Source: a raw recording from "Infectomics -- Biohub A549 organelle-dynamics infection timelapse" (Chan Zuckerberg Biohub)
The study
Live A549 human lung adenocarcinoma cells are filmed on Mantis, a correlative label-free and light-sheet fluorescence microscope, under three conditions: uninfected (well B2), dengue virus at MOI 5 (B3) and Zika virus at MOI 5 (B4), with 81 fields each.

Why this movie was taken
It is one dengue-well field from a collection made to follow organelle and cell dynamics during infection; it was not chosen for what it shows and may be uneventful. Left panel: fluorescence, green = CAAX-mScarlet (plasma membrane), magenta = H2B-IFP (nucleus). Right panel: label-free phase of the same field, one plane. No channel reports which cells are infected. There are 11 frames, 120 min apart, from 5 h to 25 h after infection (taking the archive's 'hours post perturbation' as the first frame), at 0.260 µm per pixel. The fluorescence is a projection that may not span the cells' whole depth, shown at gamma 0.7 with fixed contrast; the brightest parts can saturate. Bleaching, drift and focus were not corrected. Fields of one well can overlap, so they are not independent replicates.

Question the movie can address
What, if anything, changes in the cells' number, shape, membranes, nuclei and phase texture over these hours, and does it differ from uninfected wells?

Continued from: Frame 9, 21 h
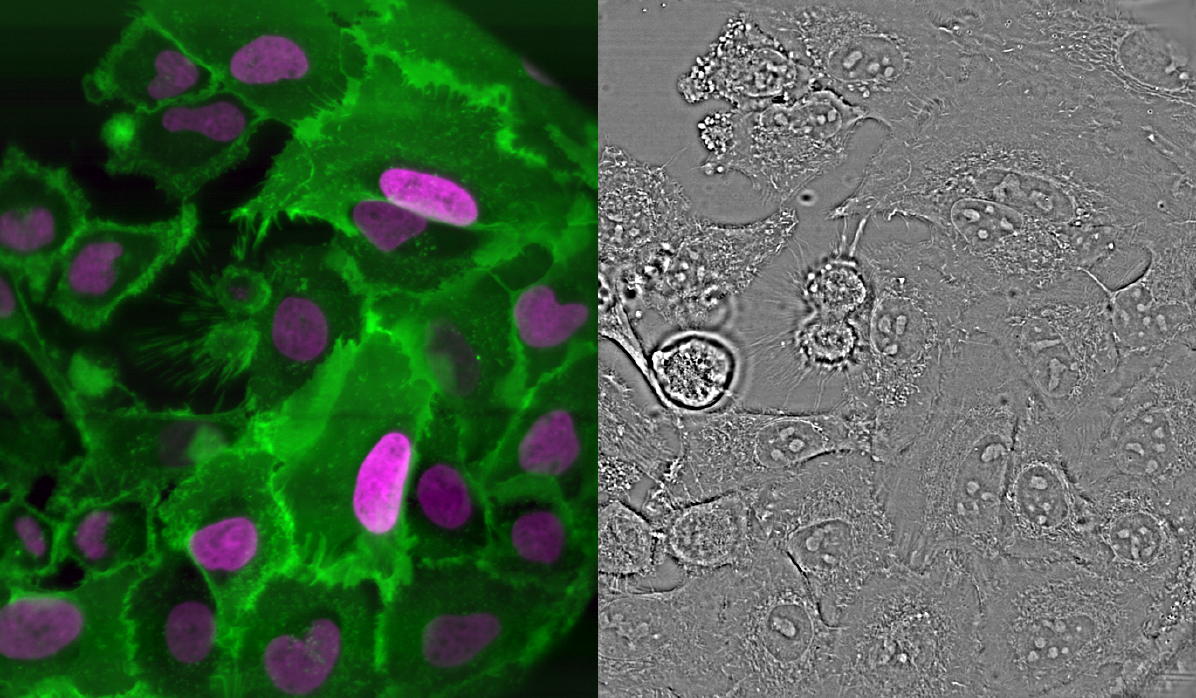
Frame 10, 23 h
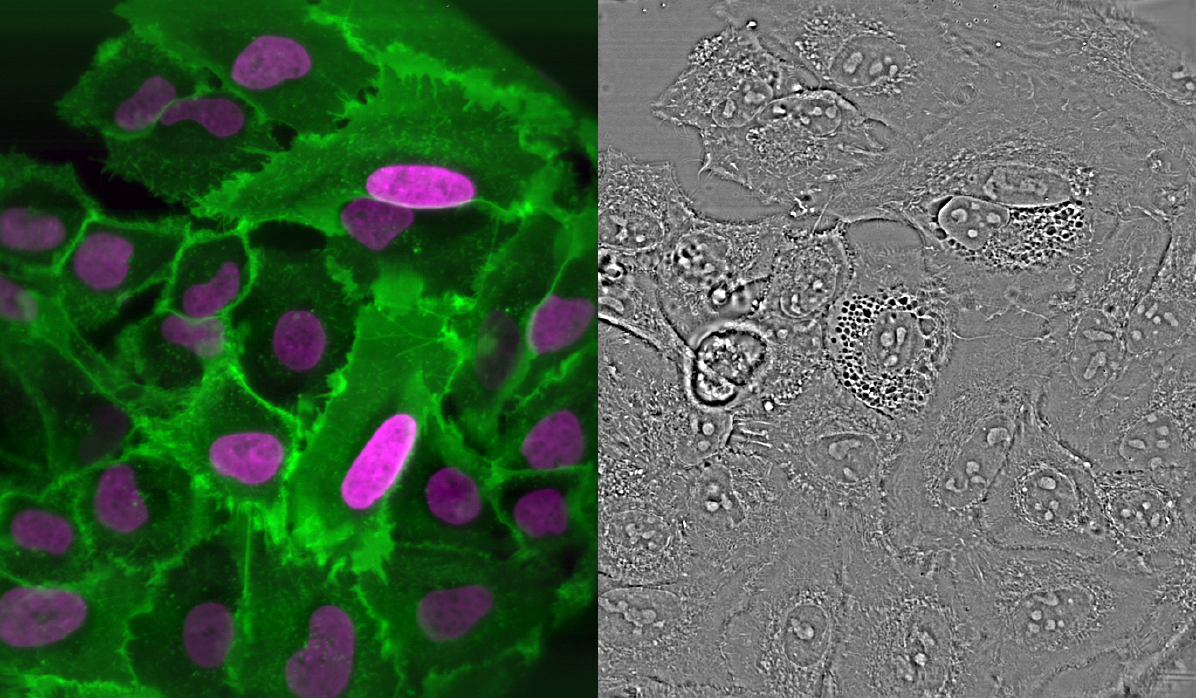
Two sister cells have filled with vacuoles around their nuclei, the first abrupt change in cytoplasm seen here. They are the oval-nucleus cell's daughters, seen newly divided six hours ago: one lies beside the newer thick pair, the other has its nucleus pressed against the very bright cell's. Neither was vacuolated at 21 h. The vacuoles, 1 to 2 µm across, are dark in phase, opposite to dense nucleoli, suggesting watery compartments rather than lipid droplets. CAAX does not clearly ring them, which weakly favours swollen ER or endolysosomes over macropinosomes. Both nuclei remain smooth, so neither cell looks apoptotic.

Zika virus causes ER-derived vacuolation in other work (PMC6971992), and another dengue field of this well shows a heavily vacuolated cell at 23 h. Three uninfected fields show only one cell with a small droplet cluster at this time. Late dengue infection, inherited from one mother, is therefore plausible, but these cells carry no infection marker.

The thick pair beside them has spread over its mother's retraction-fibre territory and made CAAX-rich contacts, confirming division. The edge pair has lost its blebs, supporting post-mitotic respreading. The refractile sphere has become smaller and lobed, still without H2B, which further favours a dying cell or corpse over mitosis.

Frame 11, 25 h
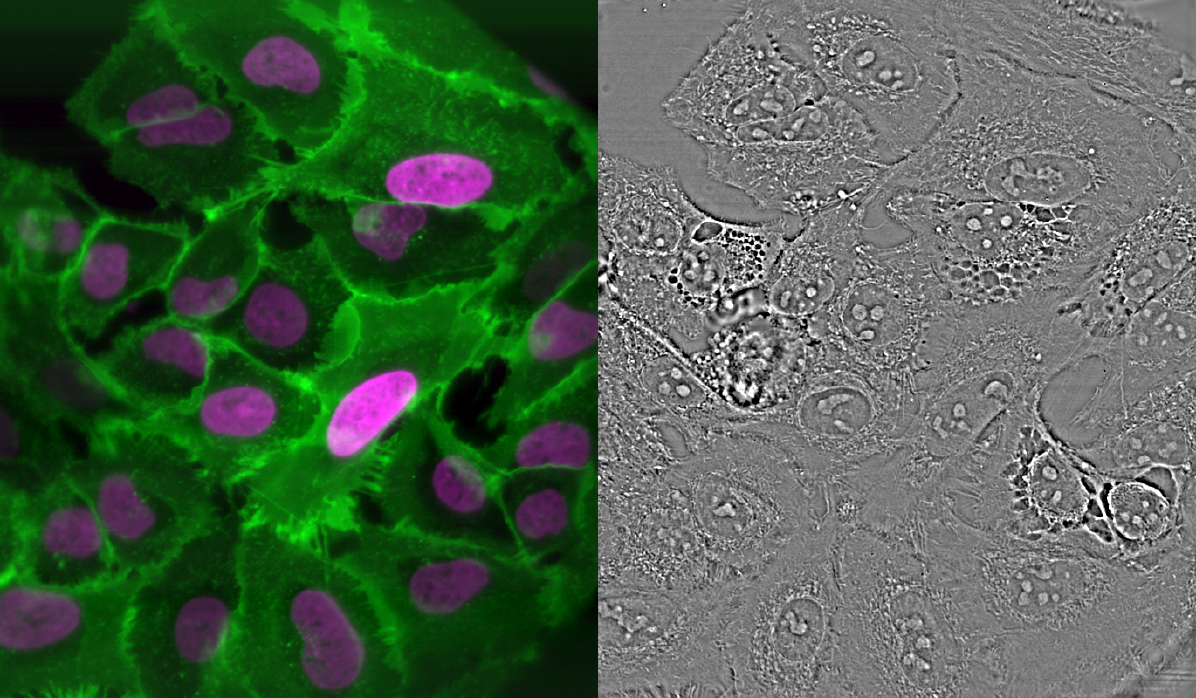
Vacuolation has proved reversible in one cell and has appeared in others. Of the two vacuolated sisters, the one near the recent daughters has cleared almost completely, and phase shows finely granular cytoplasm around a smooth nucleus with distinct nucleoli. The one beside the very bright cell keeps its vacuoles, now a paler, foam-like lattice, possibly because they fused or swelled, although focus could contribute.

Coarse pockets now surround both daughters of the early spindle cell, fresh vacuoles crowd one of the pair that divided at the left, and smaller ones fill a faint-H2B daughter. That daughter has moved about 24 µm, and a bare hole has opened near the place it left. Every clearly vacuolated cell is thus a probable daughter of a division seen here, which could reflect shared infection, recent mitosis or chance.

Three uninfected fields show only one cell with a small cluster of dark droplets, while two other dengue fields hold strongly vacuolated cells, so a link to infection is favoured but not shown. Clearance within two hours suggests a reversible swelling of ER, endolysosomes or macropinosomes.

The strongly H2B-positive cell sends a CAAX-rich lip against the cleared cell. The refractile body has become ragged, supporting a disintegrating corpse. Most cells remain spread with intact nuclei.

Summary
These A549 cells form a sheet that crawls, exchanges neighbours and keeps dividing. At the free border, ruffles rich in CAAX come and go (7 to 15 h), probably as bursts of actin assembly push membrane forward and it then folds back or is resorbed. Dividing cells round up, stay attached through retraction fibres, and respread as their nuclei enlarge and adhesions rebuild. The clearest divisions are the faint-H2B cell (daughters bridged at 15 h), the oval-nucleus cell (17 h) and the edge cell's neighbour (joined daughters at 21 h, spread by 23 h). A spindle cell, an edge cell and several others probably divided too, although two-hour sampling never caught a metaphase or anaphase plate. One broad binucleate cell persisted to 17 h, then lost its territory by 19 h, when a refractile body lay where its nuclei had been. A body nearby became ragged by 25 h, so this cell probably died, but its fate was not followed without a break. Perinuclear vacuoles appeared at 23 h in two sister cells; by 25 h one had cleared and four more cells were vacuolated. Most other cells stayed spread, with smooth nuclei and distinct nucleoli.

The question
The movie answers this partly. An automatic count of nuclei, including those cut by the field's border, rose from 19 to 26; it rose from 18 to 30, 20 to 28 and 13 to 23 in three uninfected fields and from 21 to 25 in another dengue field. Proliferation therefore continued, but migration in and out of view makes these counts too rough to compare growth. Membrane shape fluctuated without a clear lasting trend, and ruffles, retraction fibres and binucleate cells also occur uninfected. The main difference is in phase: strongly vacuolated cells late in all three dengue fields examined, against one cell with a small droplet cluster in the three uninfected fields. Masses of refractile vesicles and rounded bodies, probably dead or dying cells, also appear in the dengue fields and have no clear counterpart in those controls. This favours an effect of infection, but there is one well per condition, fields of a well may share cells, and infected cells are unmarked.

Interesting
First, the vacuoles arose within about two hours and cleared from one cell. They could be swollen endolysosomes, macropinosomes or ER. I am confident of the vacuoles and fairly confident of the reversal, since that cell can be followed from its birth. Imaging every few minutes with LAMP1, ER and dextran markers, then staining for dengue NS3 or dsRNA, in infected and uninfected wells, would test this.

Second, vacuolation runs in families. Both daughters of the oval-nucleus cell and both daughters of the spindle cell vacuolated, the first pair together at 23 h and the second together at 25 h. Two other divisions gave one vacuolated daughter each, and no cell that stayed undivided was clearly affected. Sisters may share an infection inherited from their mother, or small post-mitotic cells may be more prone to swelling or simply show it better. My confidence is low; lineage tracking with a live dengue reporter would decide.

Third, the established binucleate cell was lost while mononucleate neighbours divided. Binucleate cells persisted to 25 h in an uninfected field and in another dengue field, so loss is not their usual fate here. Failed tetraploid mitosis is one guess, detachment another; confidence is low. Tracking many binucleate cells with a cell-cycle reporter and a caspase reporter in both conditions would test it.

